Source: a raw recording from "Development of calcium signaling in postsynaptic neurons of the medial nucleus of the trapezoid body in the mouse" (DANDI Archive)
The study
MNTB neurons are glycinergic auditory relay cells, each driven by a giant glutamatergic synapse, the calyx of Held. The authors imaged calcium in brainstem slices from mice aged one day to three weeks, spanning hearing onset at about day 12, while giving receptor agonists or trains of electrical stimuli.

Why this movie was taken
It is one of many recordings across ages and drugs, and was not chosen for what it shows. The slice is from a female mouse at postnatal day 14; DHPG, an agonist of group I metabotropic glutamate receptors, was applied, but its time and dose are not stored. Left: widefield GCaMP fluorescence (brighter when calcium rises), fixed contrast, not corrected for bleaching. Right: dF/F against the first 40 s, roughly corrected for bleaching; dark grey is no change, black -10.8%, white +32.3%. Paired light and dark edges there suggest tissue movement; slowly darkening cells may be bleaching; horizontal bands or uniform shifts may be optical. The clip runs 0 to 595.2 s in 100 frames, about 6 s apart (every second raw frame, pixels binned 4x4), so brief events may be missed. Motion is uncorrected; scale is not recorded.

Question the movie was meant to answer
Does calcium in MNTB neurons of this age change during a recording with DHPG, and if so, in which cells, when and how?

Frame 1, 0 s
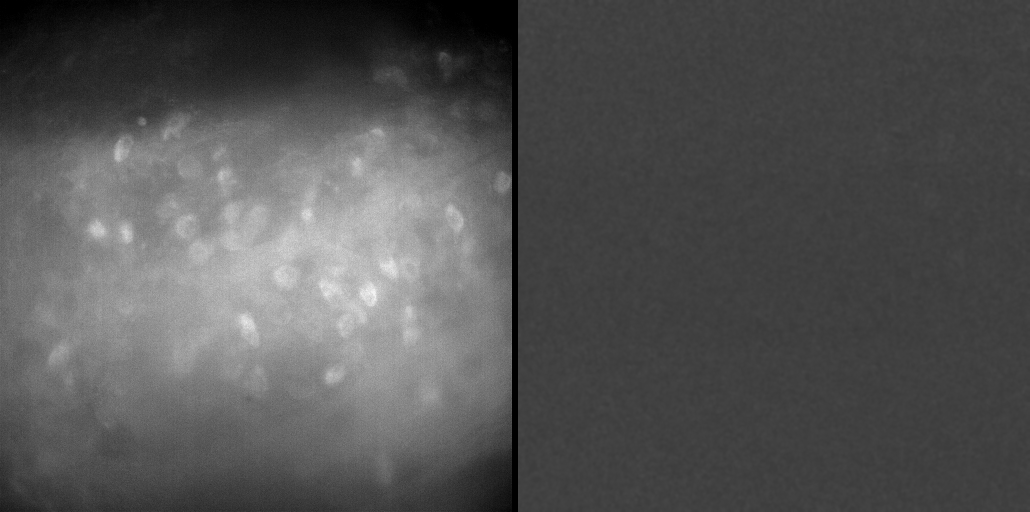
The medial nucleus of the trapezoid body relays timing and level information in the sound-localization circuit. Each principal neuron has a compact round soma, is driven by one calyx of Held, and turns that glutamatergic excitation into glycinergic inhibition of other auditory brainstem nuclei. Here a few dozen GCaMP-filled somata, round to oval, lie scattered through a diffuse glow that probably comes from neuropil and out-of-focus cells. Several have a brighter rim around a dimmer centre, as expected when the indicator is kept out of the nucleus; others are small and evenly bright, which could mean high expression, raised resting calcium or poor health, and a single frame cannot separate these.

At P14, about two days after hearing onset, the synapse is close to its mature form. DHPG bypasses it to activate mGluR1 and mGluR5, which in other neurons act through Gq and phospholipase C to make IP3, releasing calcium from the endoplasmic reticulum, and can also open cation channels. Whether these neurons still respond that way is the question.

For now dF/F is uniform across the field, so no cell departs from its baseline. That is expected within the reference period, and says nothing about absolute resting calcium.

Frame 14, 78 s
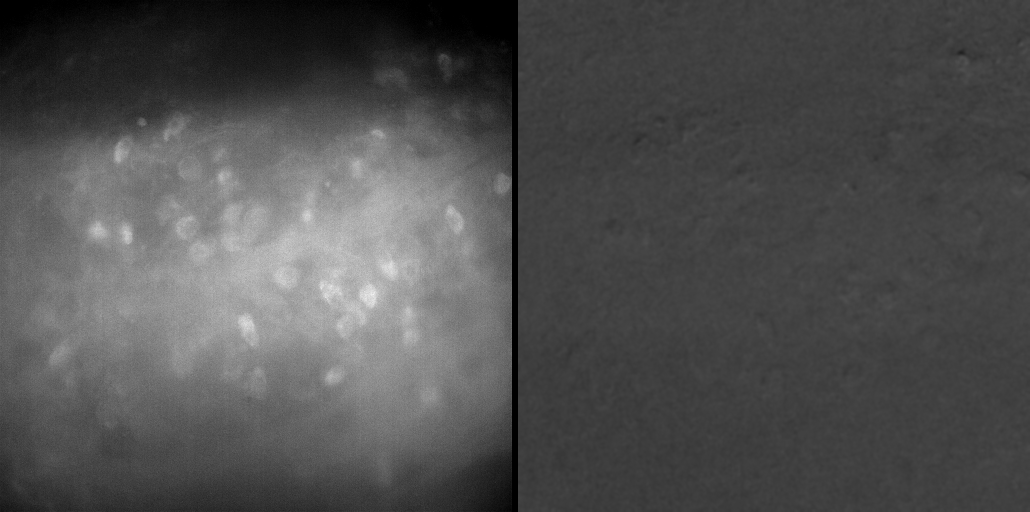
No MNTB neuron shows a convincing calcium rise during the first 78 s. No soma brightens as a whole in dF/F, as a cell-wide release of stored calcium or a sustained influx would make it do. Instead, thin paired light and dark edges appear at some cell borders from about 36 s and strengthen by 78 s, which fits the slice slowly shifting or swelling, perhaps with a small change of focus. At 72 s alone, dF/F jumps by about 4-5% along two opposite margins of the field and is back by 78 s; smooth bands that ignore cell outlines and last one sample are more likely optical than a calcium signal.

The quiet suggests that these neurons hold resting calcium steady without strong ongoing activity, although single spikes or brief transients could be missed at this sampling. It does not show that they lack functional mGluR1 or mGluR5, because DHPG may not have reached them yet. The stretch therefore works best as a baseline, with movement already limiting how small a response can be trusted.

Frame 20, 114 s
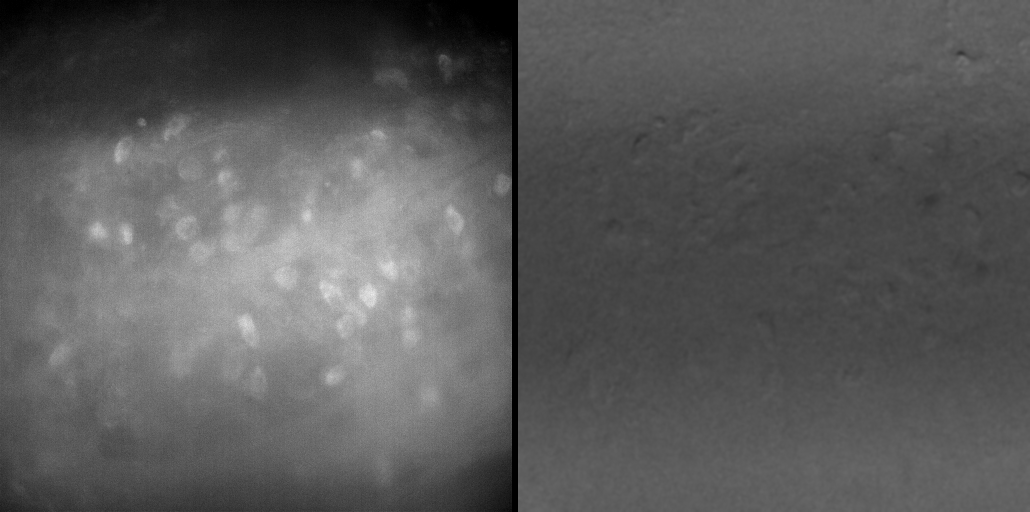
MNTB neurons still show no calcium rise up to 114 s: no soma brightens as a whole, in step with its neighbours or alone. The broad dF/F brightening along two opposite margins of the field is not a neuropil response. It spans the field in the smooth bands already seen at 72 s, ignores cell outlines, returns at 102 s, is gone at 108 s and returns again at 114 s. A drug-driven rise would more likely follow the cells and outlast one sample, so uneven illumination or stray light is the likelier cause, exaggerated where baseline fluorescence is low.

A few soma-sized patches on one side of the nucleus darken slightly and stay dark through the flicker, while paired edges at cell borders persist. Bleaching or slow drift out of focus explains this better than falling calcium. If DHPG has already arrived, it has not produced a large, sustained rise in these somata; with its timing unknown, this may still be baseline.

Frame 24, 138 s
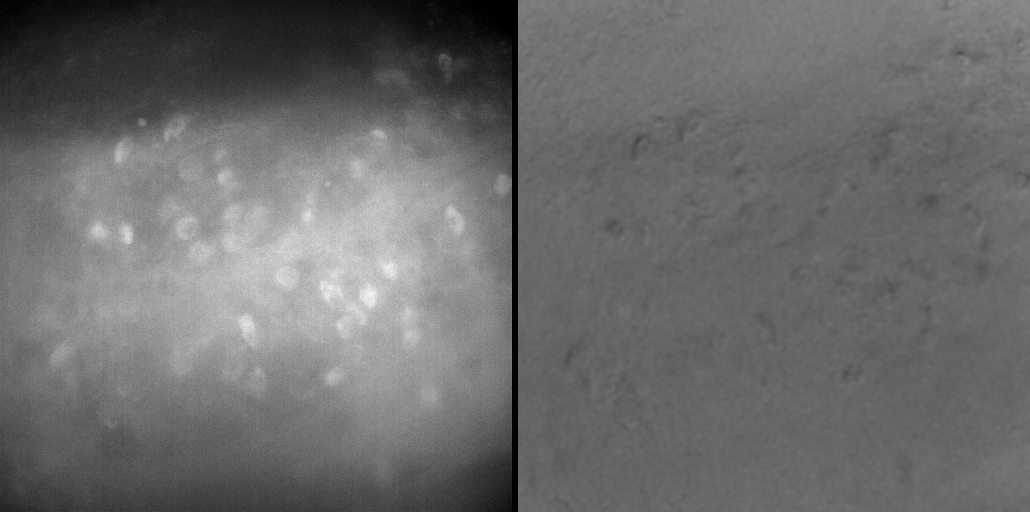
MNTB somata still show no cell-specific calcium rise, but the tissue as a whole now brightens. The earlier bands are gone at 120 s, when dF/F is near baseline, and the signal then climbs through 126, 132 and 138 s to several percent above it. Unlike the earlier flicker, this is a steady ramp over about 18 s, so it deserves attention as a possible diffuse response, for example calcium rising in neuropil, glia or out-of-focus neurons as DHPG washes in.

Against that, the rise ignores cell outlines and is strongest in the dim margin with few labelled cells, as added stray light or a change in illumination would produce. Individual somata do not exceed their surroundings, and several remain darker than them. Paired edges at cell borders also sharpen, so the slice is still shifting. If the ramp is calcium, it should hold and resolve into cells; if optical, it may reset as the bands did.

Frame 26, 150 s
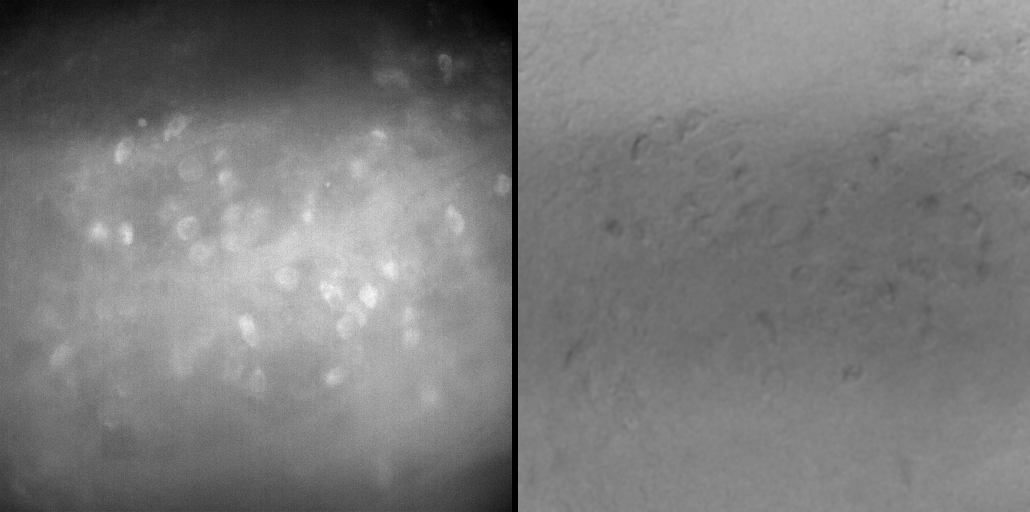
MNTB principal neurons still show no cell-specific calcium rise at 150 s, and the diffuse brightening has not resolved into responding cells. It grows slightly at 144 s, then at 150 s splits into broad bands: dF/F climbs along the two opposite margins while the zone holding most labelled somata barely changes. A group I mGluR response in principal neurons should be clearest in their somata, yet these stay level with their surroundings or darker.

The return of the banded pattern seen at 102 and 114 s makes changing illumination or stray light the better explanation for most of the ramp, although a weak neuropil or glial signal beneath it cannot be excluded. The same dark somata and paired borders persist, consistent with bleaching and slice drift. DHPG, if present, has therefore not evoked a large somatic store release or sustained influx; smaller responses could be hidden by this unstable background.

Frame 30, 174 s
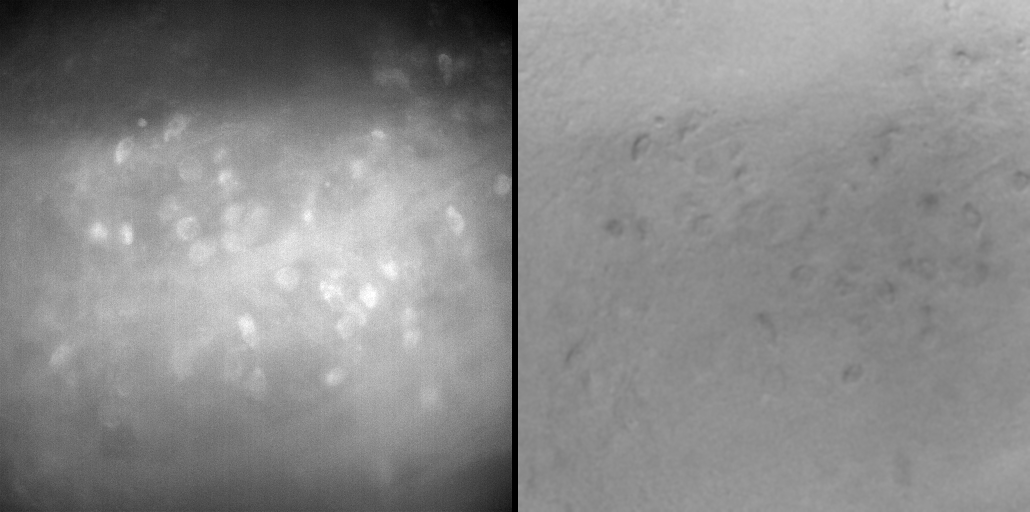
MNTB neurons still show no clear somatic calcium rise by 174 s, although some may be starting to change, and the diffuse fluorescence around them has increased. The bands fade by 156 s as dF/F rises through the cell-rich zone, then the field changes little until 174 s, when it lifts slightly again, to about 12% there and 18% in the dim margin. The elevation persists, unlike the earlier flicker, but nearly the same amount of light is added to densely and sparsely labelled tissue. It therefore looks large in the margin only because the baseline there is low. GCaMP in neuropil or deeper cells should add more where there is more labelled tissue, so stray light or haze is the better explanation.

Several bright in-focus somata stand out as darker patches because they rise fractionally less than the tissue around them, as added haze would make them do; this need not mean that their calcium fell. In the part of the nucleus nearest the dim margin, several somata that lost a little contrast at 138-156 s regain it by 174 s. That is only a return toward their earlier level, too small to call an mGluR response.

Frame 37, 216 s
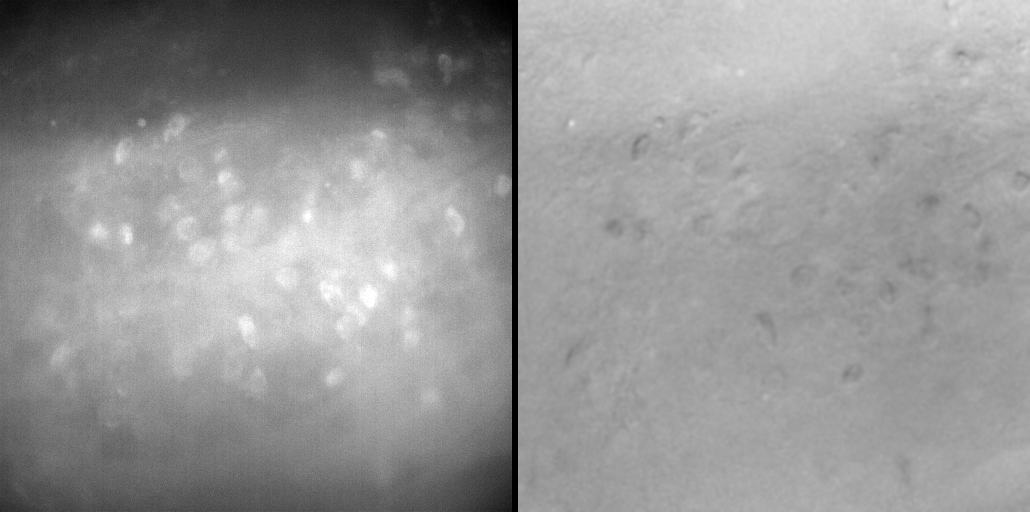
Many MNTB somata now begin a slow fluorescence rise of their own, the first change here that looks like calcium. Somata in the half of the nucleus nearest the dim margin, and labelled cells in that margin, start to climb at about 175-200 s. By 216 s the group averages about 13% above its earlier level, measured against each cell's local surroundings so that even haze cancels. Whole somata brighten without becoming sharper, and cells start within some 30 s of one another, as expected if a shared stimulus such as DHPG reached them. The slow climb fits gradual drug arrival with sustained influx or store release better than spikes.

Other somata, including many of the brightest, do not join and lose a few percent more, so dF/F shows them as dark patches. The diffuse elevation also grows slightly across both tissue types and remains mostly haze-like.

A tiny spot near the edge of the labelled nucleus is clear by 204 s and brighter through 216 s; a fainter one in the dim margin also strengthens. They could be fine processes with raised calcium or fluorescent material drifting into focus.

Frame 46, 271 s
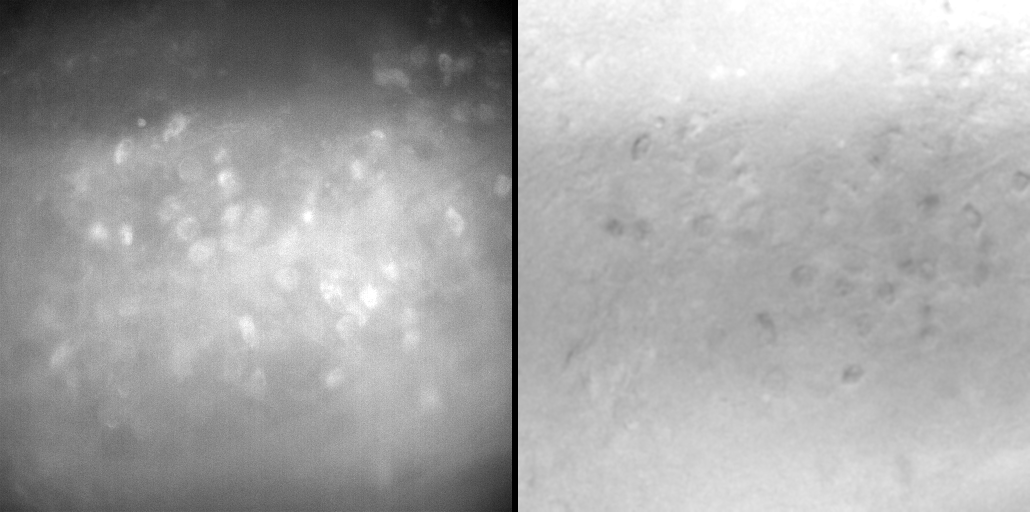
The somatic rise grows and spreads across a large subset of labelled cells. Those that began climbing near 180 s, in the nucleus as well as in the dim margin, go from about 13% above their earlier level at 216 s to about 27% at 271 s. It is easiest to see in dF/F in the dim margin, where patches over cells stand out from about 234-240 s. In raw fluorescence, round somata deep in the main field also brighten against their surroundings. Dark edges beside some cells show the slice shifting, but movement or refocusing would not readily raise whole-soma fluorescence in so many cells together. A sustained calcium rise, possibly through mGluR1/5, is the better reading.

Neighbouring somata behave differently: one climbs while another a soma's width away dims. So the response, or the ability to show one with this indicator, is not shared by all cells. Several of the brightest somata stay dark.

The bright punctum at the nucleus edge fades from 228 s and is essentially gone by 271 s, which fits either a brief calcium swelling in a fine process or a particle drifting through focus. The abrupt lift along both margins at 271 s repeats the earlier banding and is probably optical.

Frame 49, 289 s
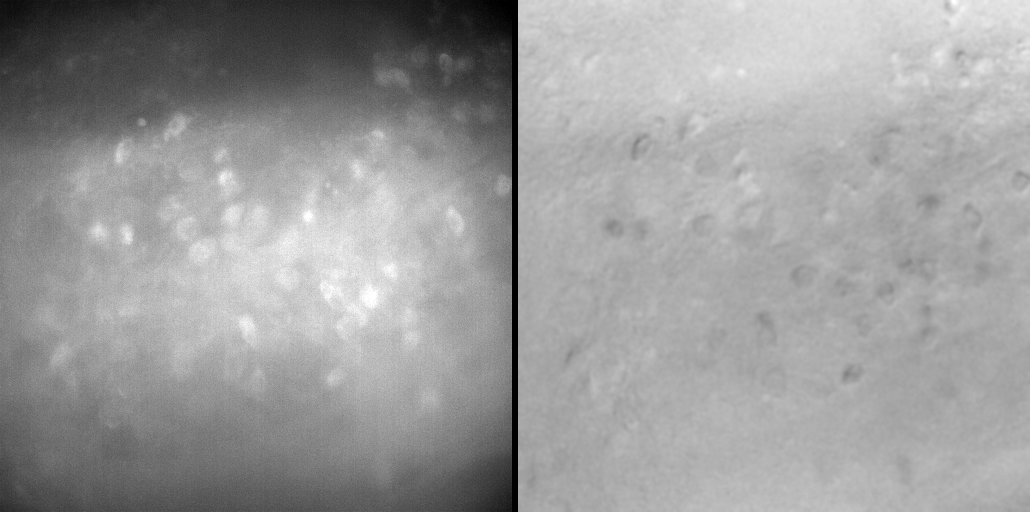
The responding MNTB somata keep rising, but more slowly, to about 29% above their earlier level by 289 s. They do not oscillate, as repeated rounds of store release might make them do; the smooth climb is closer to a sustained influx or a slow, graded release. The labelled cells in the dim margin brighten as whole somata, although dark borders beside some show displacement as well. In the main cluster the pale soma seen more clearly at 283-289 s belongs to the same rising group and is not a change at one edge alone.

The brightening along both margins at 271 s has largely gone by 277 s, and its abrupt loss across sparsely and densely labelled tissue alike supports an optical origin. Beneath it the diffuse elevation persists with little further change. Somata that are darker than their surroundings stay so, which separates a responding from a non-responding population and argues against a change in light level as the cause of the somatic rise.

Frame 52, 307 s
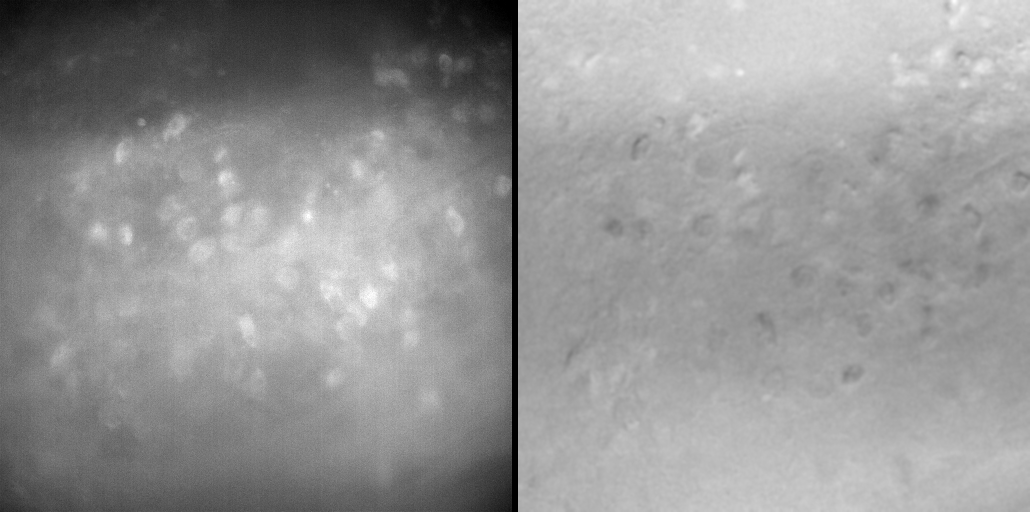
The responding somata rise further, to about a third above their earlier level by 307 s, while the diffuse fluorescence around them starts to fall. Cells in the dim margin, paired large somata and several rounded cells in the main cluster all contribute. That the cells keep climbing as the surrounding light drops shows that the two signals are separate: the somatic change is not produced by the haze.

At 307 s dF/F drops abruptly by about 3% through the cell-rich zone after little change to 301 s, while the two margins stay raised. The loss crosses the tissue between somata as a smooth band, so this is probably the recurring optical banding over a fading haze and not calcium being cleared from neurons.

A tiny spot near one faint soma becomes clearer from about 289-295 s and persists. It could be a fine process with raised calcium, but refocused debris is equally possible. The non-responding somata remain dark, neither recovering nor oscillating.

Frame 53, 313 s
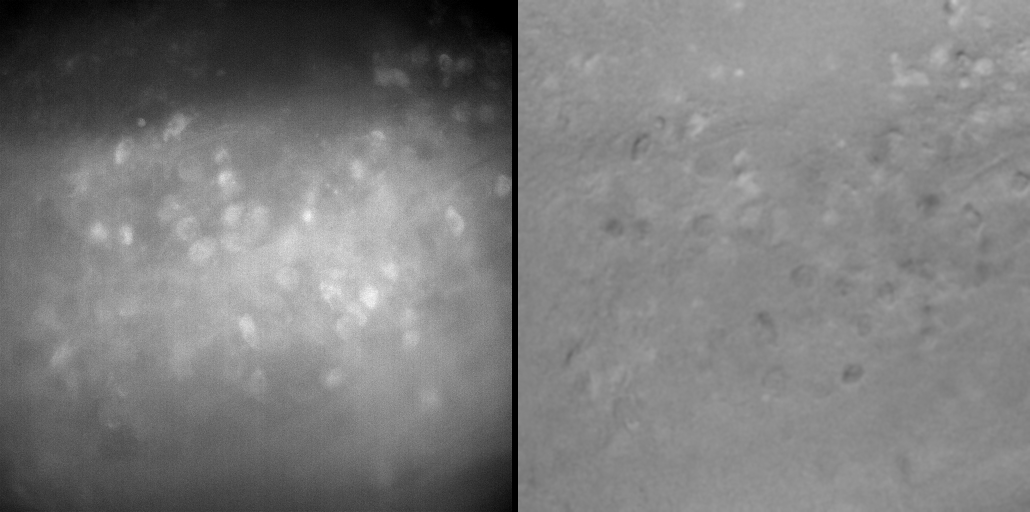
The responding MNTB somata hold their raised fluorescence at 313 s, about 35-37% above their earlier level, although the light around them falls sharply. The margins lose about 8% of dF/F in one sample and come down nearly to the cell-rich zone, which changes much less. Between 301 and 313 s the loss is nearly the same amount of light in tissue with many labelled cells and with few. So even and fast a loss fits haze or stray light ending, not neuropil or glia clearing calcium. With the haze lower, cell-specific changes become easier to trust.

The pale patches in dF/F, in the dim margin and over rounded somata of the nearby nucleus, are cells that have been rising since about 180 s. Dark edges beside some of them still show displacement, but a shift alone would not leave whole somata brighter. The dark somata keep their outlines, so their contrast does not depend on the banding.

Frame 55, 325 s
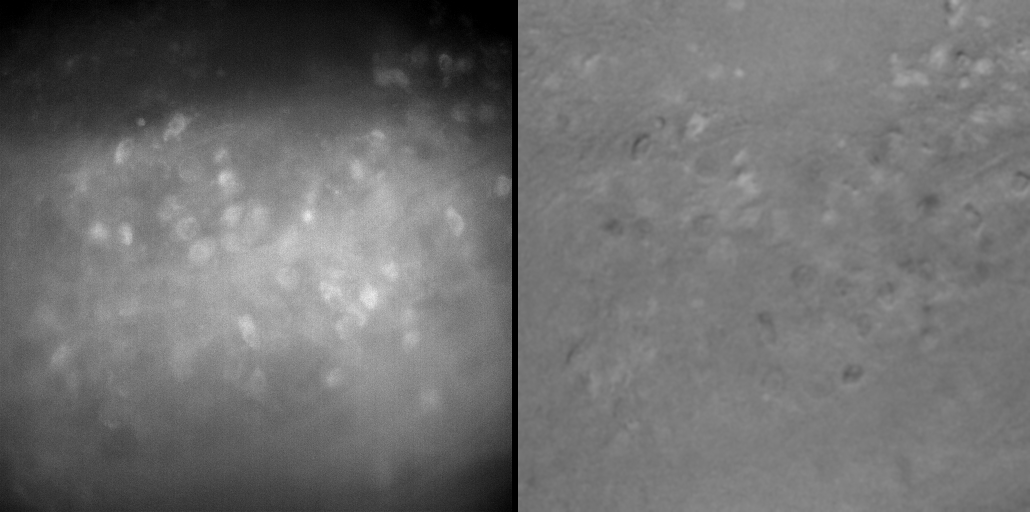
The somatic response approaches its maximum at 325 s, with responding MNTB somata and labelled cells in the dim margin averaging about 40% above their earlier level. Some margin cells already peak at 318-325 s. Near-simultaneous peaks in cells at different places, and probably different depths, suit a shared drug-driven signal better than each cell drifting through focus. The sustained level fits calcium entry or continued release balanced by extrusion; the movie cannot say which.

Part of the diffuse elevation is now lost. At 319 s both margins brighten again while the cell-rich zone dips slightly. By 325 s that banding is gone and the whole field sits a few percent below its 313 s level, though still above baseline. Cell-rich and sparsely labelled tissue fall together within one sample, so less stray light or haze explains this better than neuropil or glia clearing calcium. The dark somata, including a neighbouring pair in the main cluster, do not join the rise; they stand out a little less as the background falls.

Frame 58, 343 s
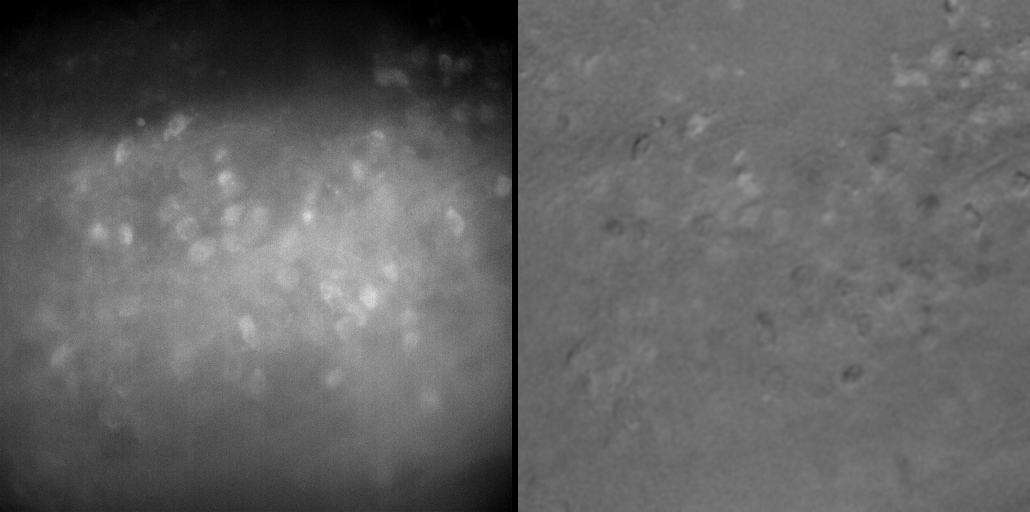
The responding MNTB somata reach a plateau at 325-343 s and the first of them begin to decline. The group stays close to 38-39% above its earlier level, with most cells in the main cluster peaking at about 330-342 s. The two adjoining large somata that stand out as paler patches belong to this group: their own fluorescence has climbed since about 180 s, so their pallor is not just refocusing against a falling background. They respond alongside other somata, so the change is not confined to one pair.

The diffuse elevation keeps shrinking while these cells stay high. By 343 s dF/F has fallen a few percent in densely and sparsely labelled tissue alike, though it remains above baseline; fading haze or stray light explains a loss shared so evenly better than neuropil or glia clearing calcium. The persistently dark somata neither recover nor oscillate, leaving a clear contrast between cells that rose and cells that did not.

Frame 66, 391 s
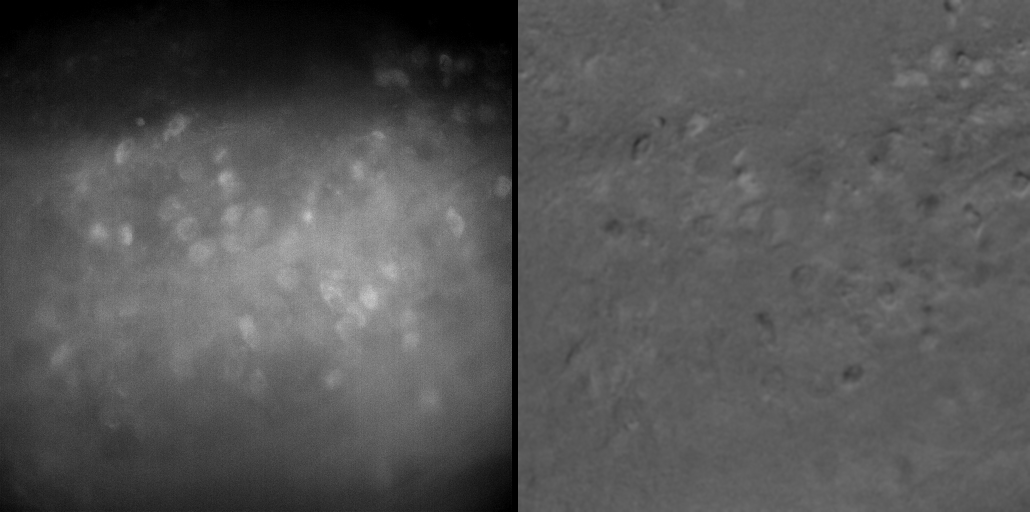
The responding MNTB somata now come down slowly together, from about 38% above their earlier level at 343 s to about 25% at 391 s. The fall is shared by cells in the dim margin and the main cluster, including the two adjoining large somata, and is smooth, without oscillation. Calcium being extruded or re-stored as DHPG washes out or its receptors desensitize would look like this; bleaching probably adds to the decline but would not produce the preceding rise. Other somata scarcely change over the same period, so these cells are not dimming simply because the whole field is.

The diffuse elevation also drains away. dF/F in the tissue slips gradually to 367 s, the margins brighten at 373 and 385 s in the recurring bands, and by 391 s the field is about 5% above baseline. Its even extent across densely and sparsely labelled tissue still favours fading haze or imperfect bleaching correction. The dark somata stay dark and mixed edges in the dim margin persist, so displacement remains superimposed on the calcium-like signal.

